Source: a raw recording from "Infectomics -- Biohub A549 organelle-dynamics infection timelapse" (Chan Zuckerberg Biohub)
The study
Live A549 human lung adenocarcinoma cells carrying fluorescent reporters are filmed on Mantis, a combined label-free and light-sheet microscope, under three conditions: uninfected, dengue virus (MOI 5) and Zika virus (MOI 5). Each condition is one well with 81 fields.

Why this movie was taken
It is one field of the dengue well, B3, part of a systematic collection for comparing organelle and cell dynamics between conditions; it was not chosen for what it shows. Left panel: fluorescence, green = CAAX-mScarlet (plasma membrane), magenta = H2B-IFP (nucleus). Right panel: label-free phase of the same field, one plane. 11 frames, 120 min apart, from 5 h to 25 h after infection (taking the archive's 'hours post perturbation' as the first frame); 0.260 µm per pixel. Limits: no channel reports which cells are infected. The fluorescence is a projection that may not span the cells' whole depth, shown with gamma 0.7, and the brightest parts can saturate. There is no added correction for bleaching, drift or focus. Fields of one well can overlap, so they are not independent replicates.

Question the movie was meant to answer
What, if anything, changes in the shape, membrane, nuclei, number or behaviour of the cells over this period after dengue virus is added, and does it differ from uninfected cells?

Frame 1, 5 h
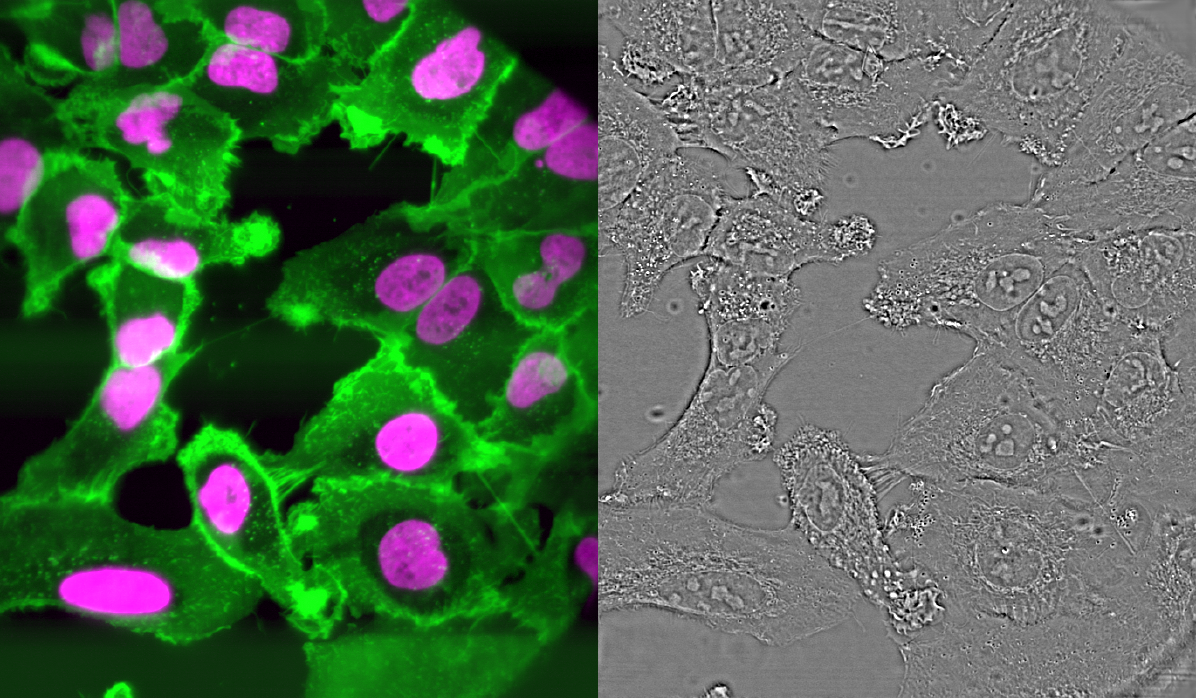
These are A549 cells, lung adenocarcinoma epithelial cells that spread, crawl, divide and hold loosely to their neighbours. The lipid-anchored CAAX reporter marks plasma membrane, brightest where membrane folds or stacks, and H2B marks chromatin. In other work, dengue virus enters by endocytosis, fuses from acidified endosomes and copies its RNA on remodelled ER membranes in the cytoplasm, with new virions typically released from about half a day onward. The movie asks whether that load, and the interferon response A549 cells can mount, alters shape, adhesion, division or survival. No marker identifies infected cells, so any change needs the uninfected wells for comparison.

At 5 h the cells look alive and well attached. They form an incomplete sheet around open gaps, and their free margins carry CAAX-rich ruffles, fine spikes and knob-like protrusions that are also rough in phase, suggesting active edges. Thin fibres, probably retraction fibres or membrane tethers, link some cells across gaps. Most nuclei are smooth and intact with clear nucleoli; one is strongly lobed, and closely paired nuclei could be recent daughters or binucleate cells. I see no clear mitotic or fragmented nuclei. Any early viral translation or replication would be invisible here, so this serves as the movie's starting point, though not an uninfected baseline.

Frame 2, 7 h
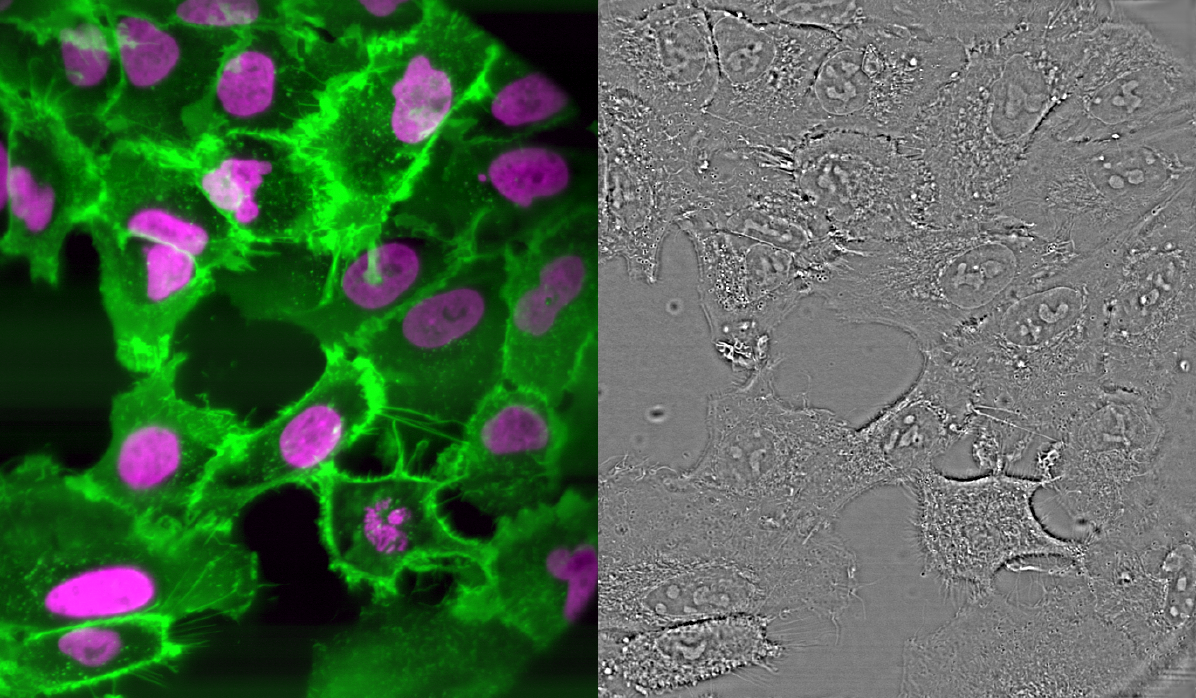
The cells have moved quickly into the free space. Over two hours, neighbours advanced their margins until the upper gap closed and the central one shrank to a smooth-edged hole, so adhesion and actin-driven spreading clearly still work. CAAX-rich ruffles and spikes now lie where cells meet or overlap. A CAAX line also separates some closely paired nuclei, so those pairs are neighbouring cells rather than binucleate ones.

One cell below the hole has probably entered mitosis. Its H2B has condensed into separate clumps in a rough ring, phase no longer shows a nuclear outline or nucleoli, and its body has drawn in, leaving concave edges between anchored corners and retraction fibres. This fits prometaphase with incomplete rounding; apoptotic chromatin breakdown is less likely but needs the next frame. The strongly lobed nucleus, if it is the same one, persists without fragmenting. Nothing here is specific to dengue: migration and division are normal A549 behaviour.

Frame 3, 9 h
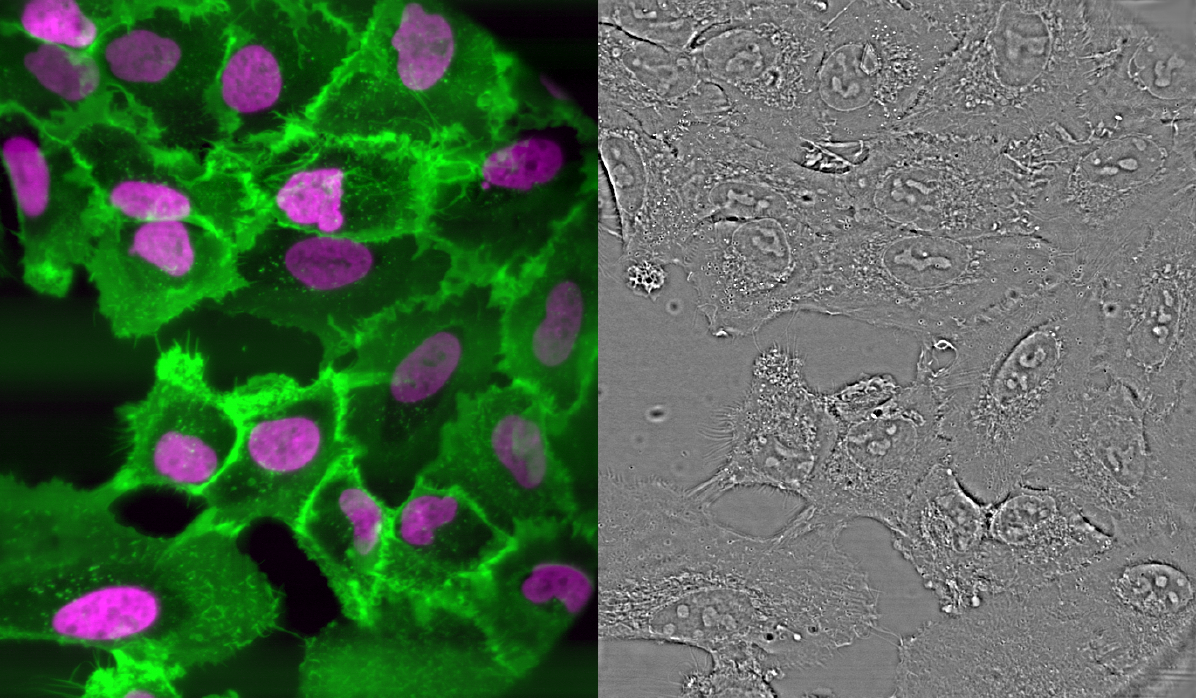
The mitotic cell has segregated its chromatin and furrowed: two separate H2B nuclei now sit where the clumped chromatin was, with a CAAX-rich boundary between them about four times brighter than the membrane signal over the nuclei. Phase shows nuclear outlines again and a dense spot where the cells meet, so within two hours the cell divided its chromatin, rebuilt its envelopes and drew its surface in between the daughters. Final separation (abscission) cannot be judged from one frame. This rules out the apoptotic reading of the clumped H2B. The daughters have also spread, and the small gaps around the parent cell are mostly filled.

Elsewhere the sheet is still rearranging. The cell bridge on the left side of the central hole has parted: the upper cell now has a broad, spiky margin, while the lower one ends in a CAAX-rich, ruffled knob, probably membrane gathered as its extension retracted. Loose junctions and crawling could explain this without cell damage. The lobed nucleus has moved about 20 µm and remains intact. I see no dying cells; if these cells are infected, dengue has not stopped their chromatin segregation or motility.

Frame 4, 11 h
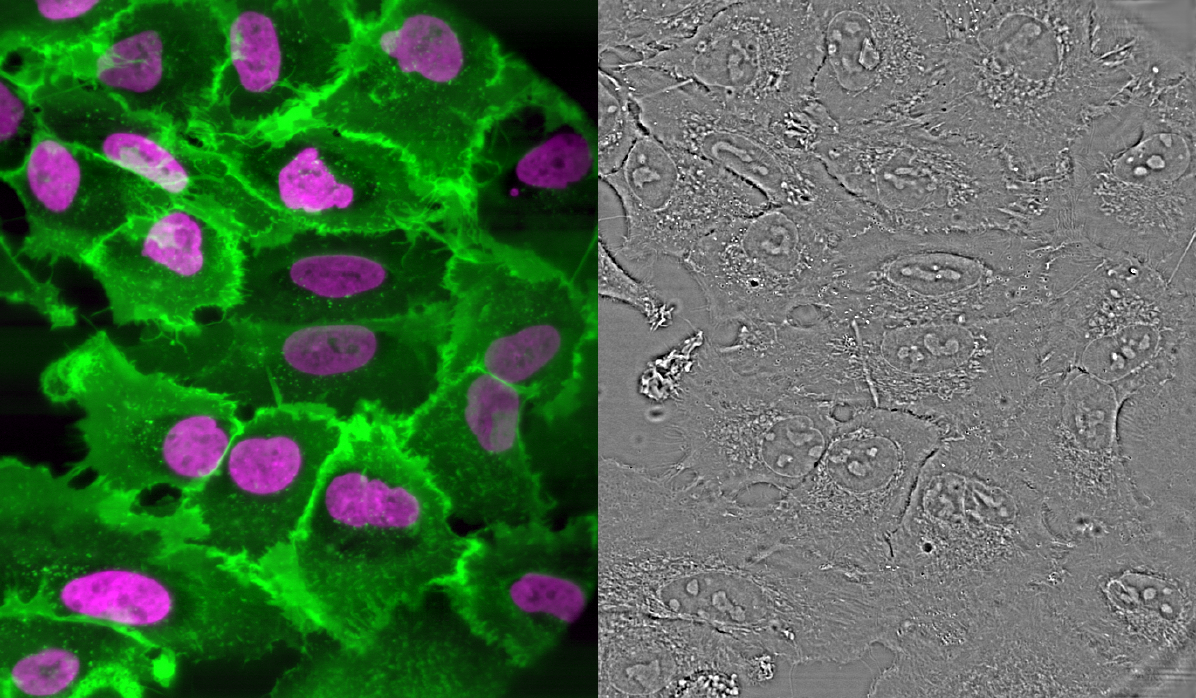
The division seen at 9 h has not held. The two daughters below the central hole appear to have become one spread cell: the CAAX-rich boundary between them is gone, with membrane signal now flat across the pair, and where two nuclei lay there is one broad, lobed H2B mass with a seam across it and many nucleoli in phase. Cytokinesis very probably regressed, leaving two pressed-together nuclei. Daughters sliding over each other remain a less likely alternative. Cancer cells such as A549 sometimes fail cytokinesis, so this alone does not indicate dengue.

Migration meanwhile nearly closed the central hole. The dim nucleus that lay to its right apparently moved about 26 µm into it with its cell, and the cells below flattened their ruffled, CAAX-rich ridges into broader lamellae. On the right side a dark patch in CAAX is mostly not a gap: phase shows a thin, weakly labelled cell filling it, with only a small slit lower down between neighbours. That cell keeps a small H2B body beside its nucleus that has been there since the first frame, probably a micronucleus left by an earlier division. The strongly lobed nucleus is still intact. I see no dying cell.

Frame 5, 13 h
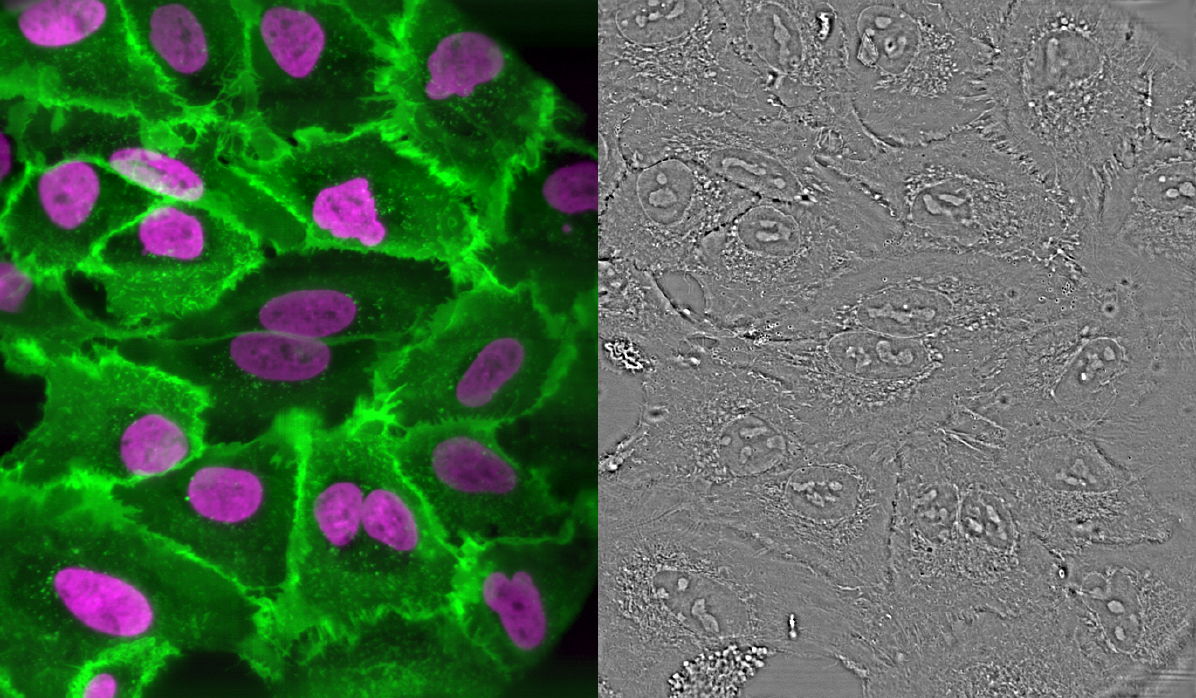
The suspected failed cytokinesis now looks firmer. The cell below the former hole holds two separate, smooth H2B nuclei side by side, each with nucleoli in phase and no CAAX boundary between them, inside one shared outline. The broad lobed mass at 11 h was therefore probably two overlapping nuclei, leaving this cell binucleate.

The central hole has closed. The two cells with dim nuclei have slid together into close apposition with a thin CAAX line between them, so they remain separate neighbours. On the left, the ruffled knob has flattened and cells have bridged much of the remaining gap, while the spiky cell shows short CAAX-rich ridges over its surface, probably microvilli or small folds.

The strongly lobed nucleus persists, and the upper-right and lower-right nuclei look more indented. At the lower left edge a CAAX-rich cell is strongly granular in phase, suggesting a thick, ruffled or rounding cell; it is cut off, so mitosis, retraction and early death all remain possible. No dengue-specific change is evident.

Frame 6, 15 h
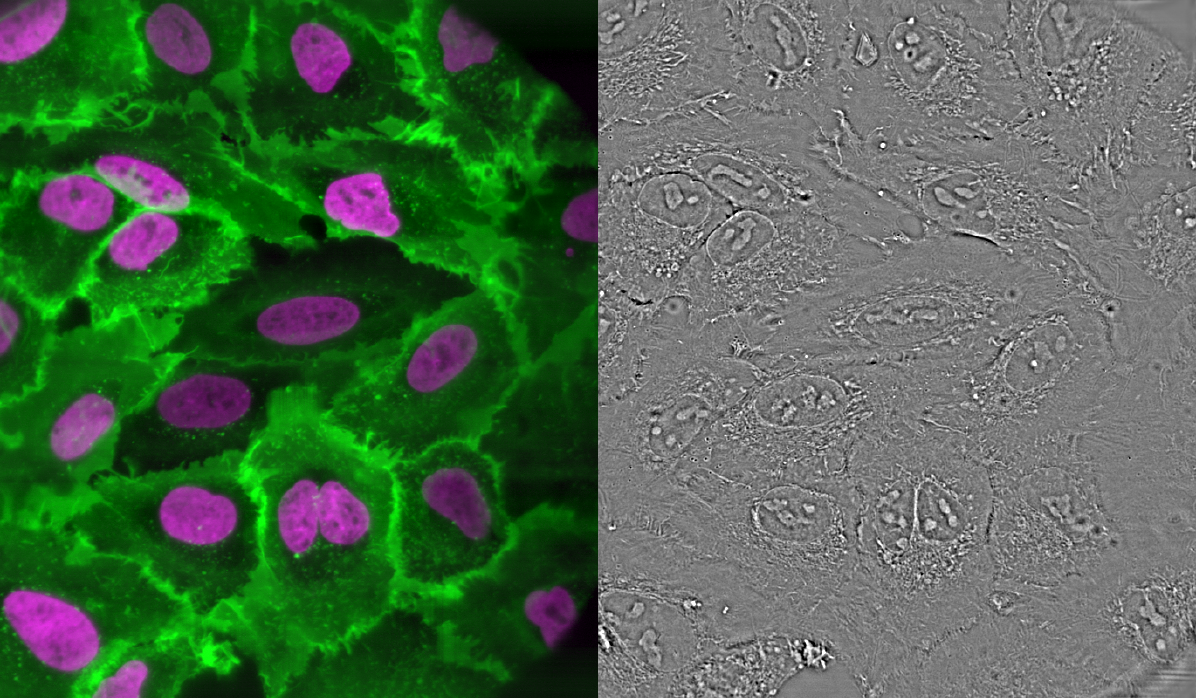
The sheet is still rearranging by crawling, with cell-cell contacts loose enough for neighbours to swap. The two dim-nucleus cells that were pressed together have separated: the lower nucleus moved about 23 µm away while the upper one barely shifted. The cell beside it, on the side it moved toward, crawled away by a similar distance (about 19 µm), flattening its rough, CAAX-rich surface into a broad, smooth lamella that helped fill the left gap. Folded membrane was probably taken up into spreading.

The binucleate cell keeps its paired nuclei inside one shared outline. Phase shows a sharp seam between them, but CAAX appears only as faint spots there, so a complete dividing membrane is unlikely. Mitochondria or vesicles probably make up the phase granules gathered around them.

The granular cell at the lower left is now more spread, with an intact H2B nucleus, which argues against mitosis or early death. A small hole has opened beside the cell with the lobed nucleus, probably as neighbours pulled apart. I see no new mitosis, death or dengue-specific change.

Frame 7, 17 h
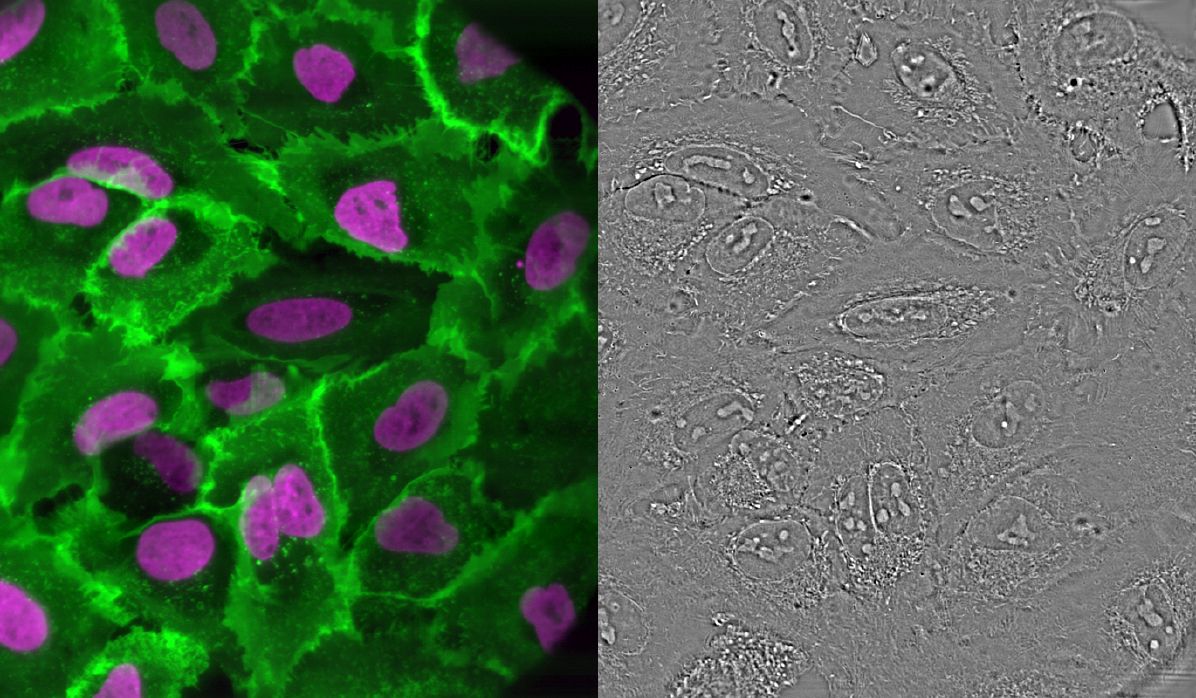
The lower dim-nucleus cell has very probably divided within this interval. Two smaller nuclei with the same faint H2B now flank its old position, about 27 µm apart, and both show outlines in phase, so chromatin segregation and envelope rebuilding were done between frames. A short, dense rod lies midway between them in phase, probably the midbody, the last bridge joining two daughters. CAAX-rich membrane also lies between them, but overlapping neighbours contribute to it, and the earlier regression warns against calling cytokinesis complete. Mitosis itself was not seen. The other dim-nucleus cell remains beside them, undivided, so some cells still cycle at 17 h, whether or not they are infected.

The binucleate cell has narrowed and reached toward the daughters, probably filling space freed as their parent rounded up. Its nuclei overlap but stay paired.

At the upper right, a cell margin has thickened into a CAAX-rich edge with two new holes beside it, the smaller crossed by tethers, probably by retraction. The lower-left cell is again folded and granular, with its visible nucleus intact. I see no clear death or dengue-specific change.

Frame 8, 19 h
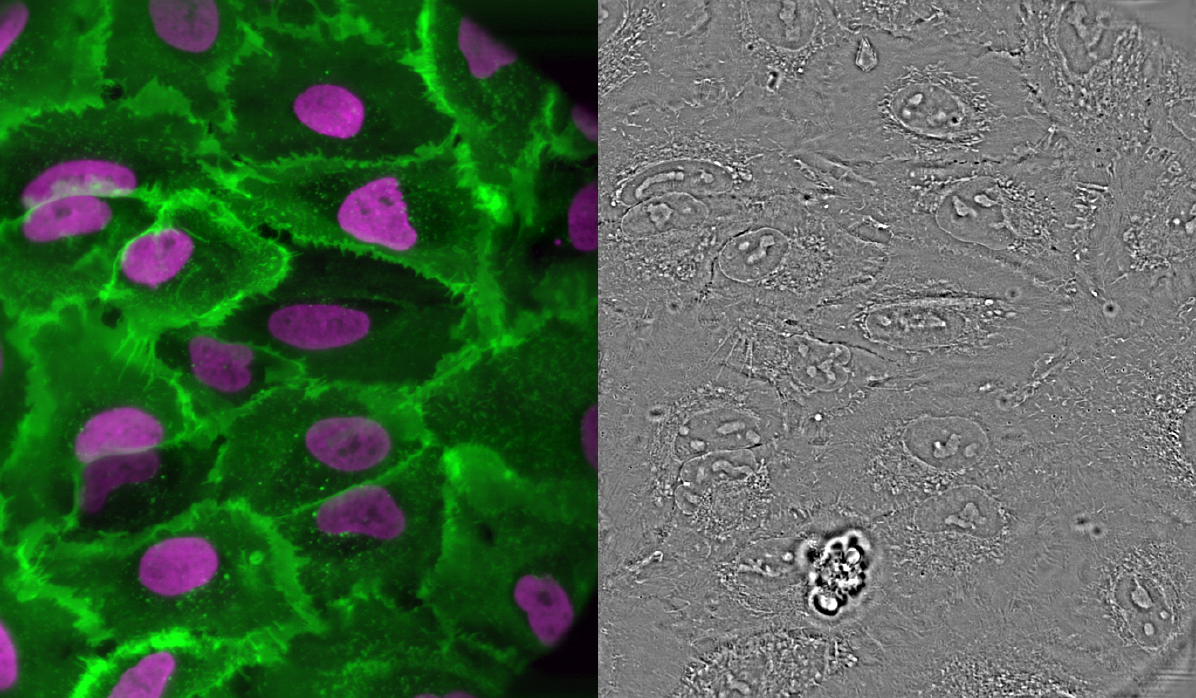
The binucleate cell has probably died, the first likely death in this field. Its paired H2B nuclei are gone, and near their old position phase shows a compact cluster of refractile, bleb-like bodies about 17 by 23 µm across. This looks like an apoptotic or otherwise collapsed cell. The cluster has no matching H2B, and only a small CAAX ring lies within its footprint, so the remains may sit above the projected depth or have lost their reporters. Debris drifting in while the cell crawled away is less likely.

The two cells to its right have moved about 15–18 µm into the space, with a CAAX line between them, so neighbours quickly resealed the sheet. Failed cytokinesis could have killed this cell; dengue could too, but one death cannot tell them apart.

The dim-H2B daughters are now about 40 µm apart with brighter cells between them, which supports completed cytokinesis. Both upper-right holes have also closed, so surviving cells still migrate well.

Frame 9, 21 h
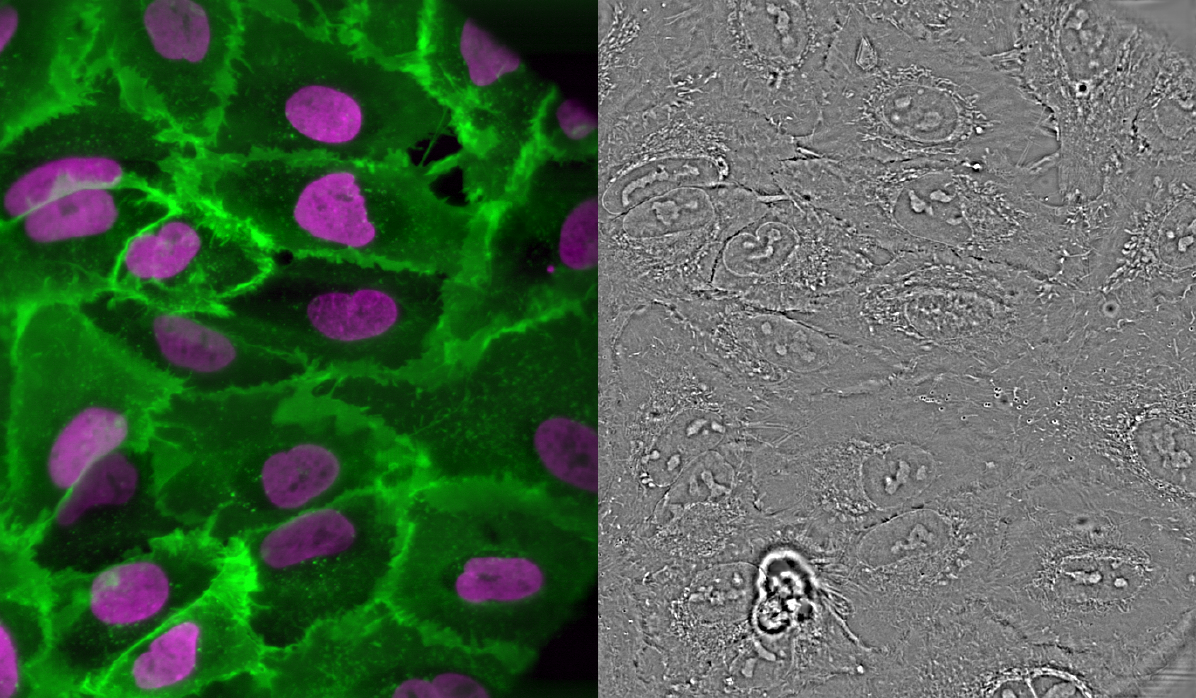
The surviving cells are carrying the refractile remains along and closing around them. The cluster moved about 15 µm, matching the displacement of the bright-nucleus cell beside it, so it is probably stuck to, wedged against or partly engulfed by that cell. It still has no matching H2B. The cell below has extended a CAAX-rich, ruffled fan next to it, with radiating folds in phase; this could be gap closure, extrusion or early uptake of the corpse.

Several cells in the lower half, including the apposed pair, shifted the same way by about 15 µm, while an upper cell barely moved, so this is migration rather than drift. The lobed-nucleus cell also moved about 11 µm in that direction. On the other flank of the upper-right cell a new gap with thin tethers has opened, roughly 30 µm from the larger hole that closed by 19 h, as neighbouring margins pulled apart.

The dim-H2B cell that had not divided now has an indented nucleus with coarser, thread-like H2B and indistinct nucleoli in phase, while the nearby daughter keeps smooth chromatin and clear nucleoli. This fits early prophase, with chromosomes condensing and nucleoli dispersing. No second death is clear, and nothing is specific to dengue.

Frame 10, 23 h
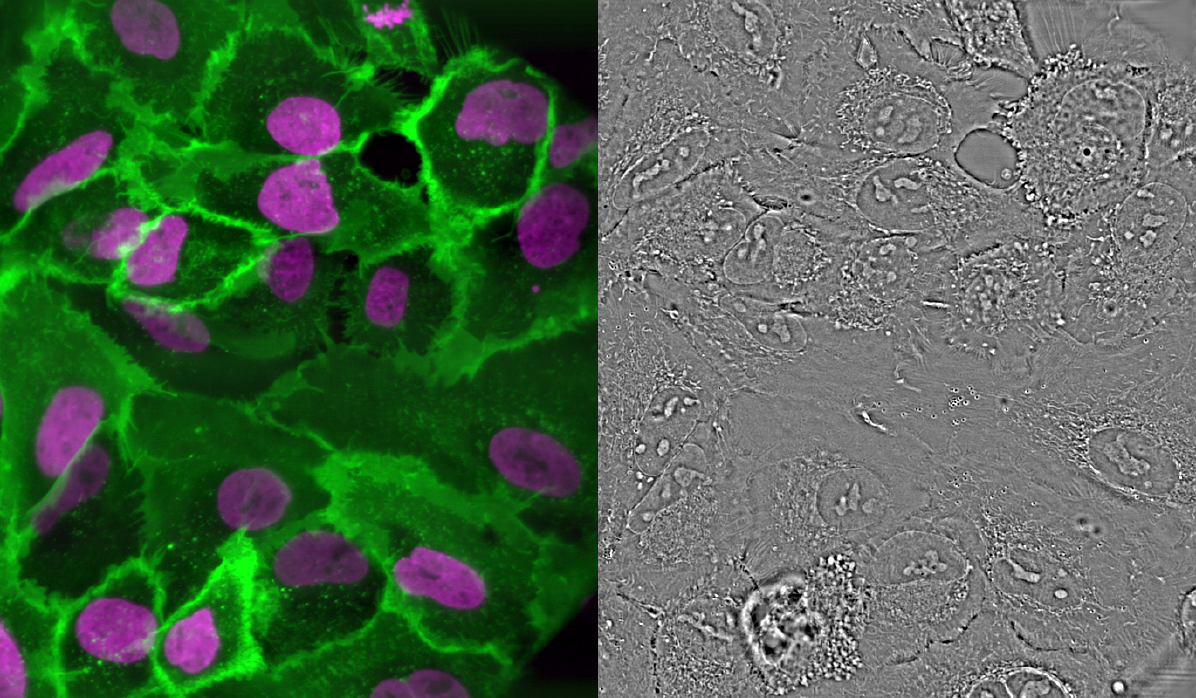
Another dim-H2B cell has very probably divided: two smaller, similarly dim nuclei now lie about 26 µm apart where the single indented nucleus was, and spiky margins face each other across a narrow gap. A short, dense rod there in phase may be a midbody. This supports the prophase reading at 21 h, and means that this cell went from early condensation to two re-formed nuclei within about two hours.

At the top edge, one cell has intense, clumped H2B with short chromosome-like arms projecting from a band, and taut fibres at its border. It is probably mitotic, near metaphase, although it is cut off and has not fully rounded.

The upper-right cell has gathered a thick, CAAX-rich, knobbly margin beside a rounded gap, suggesting contraction. The refractile remains now lie over the CAAX-rich cell that reached toward them at 21 h, so that cell may be holding or engulfing them. It is similarly knobbly in phase, with a somewhat smaller but unfragmented nucleus; retraction, uptake or early stress could explain this. Division continues, and nothing is dengue-specific.

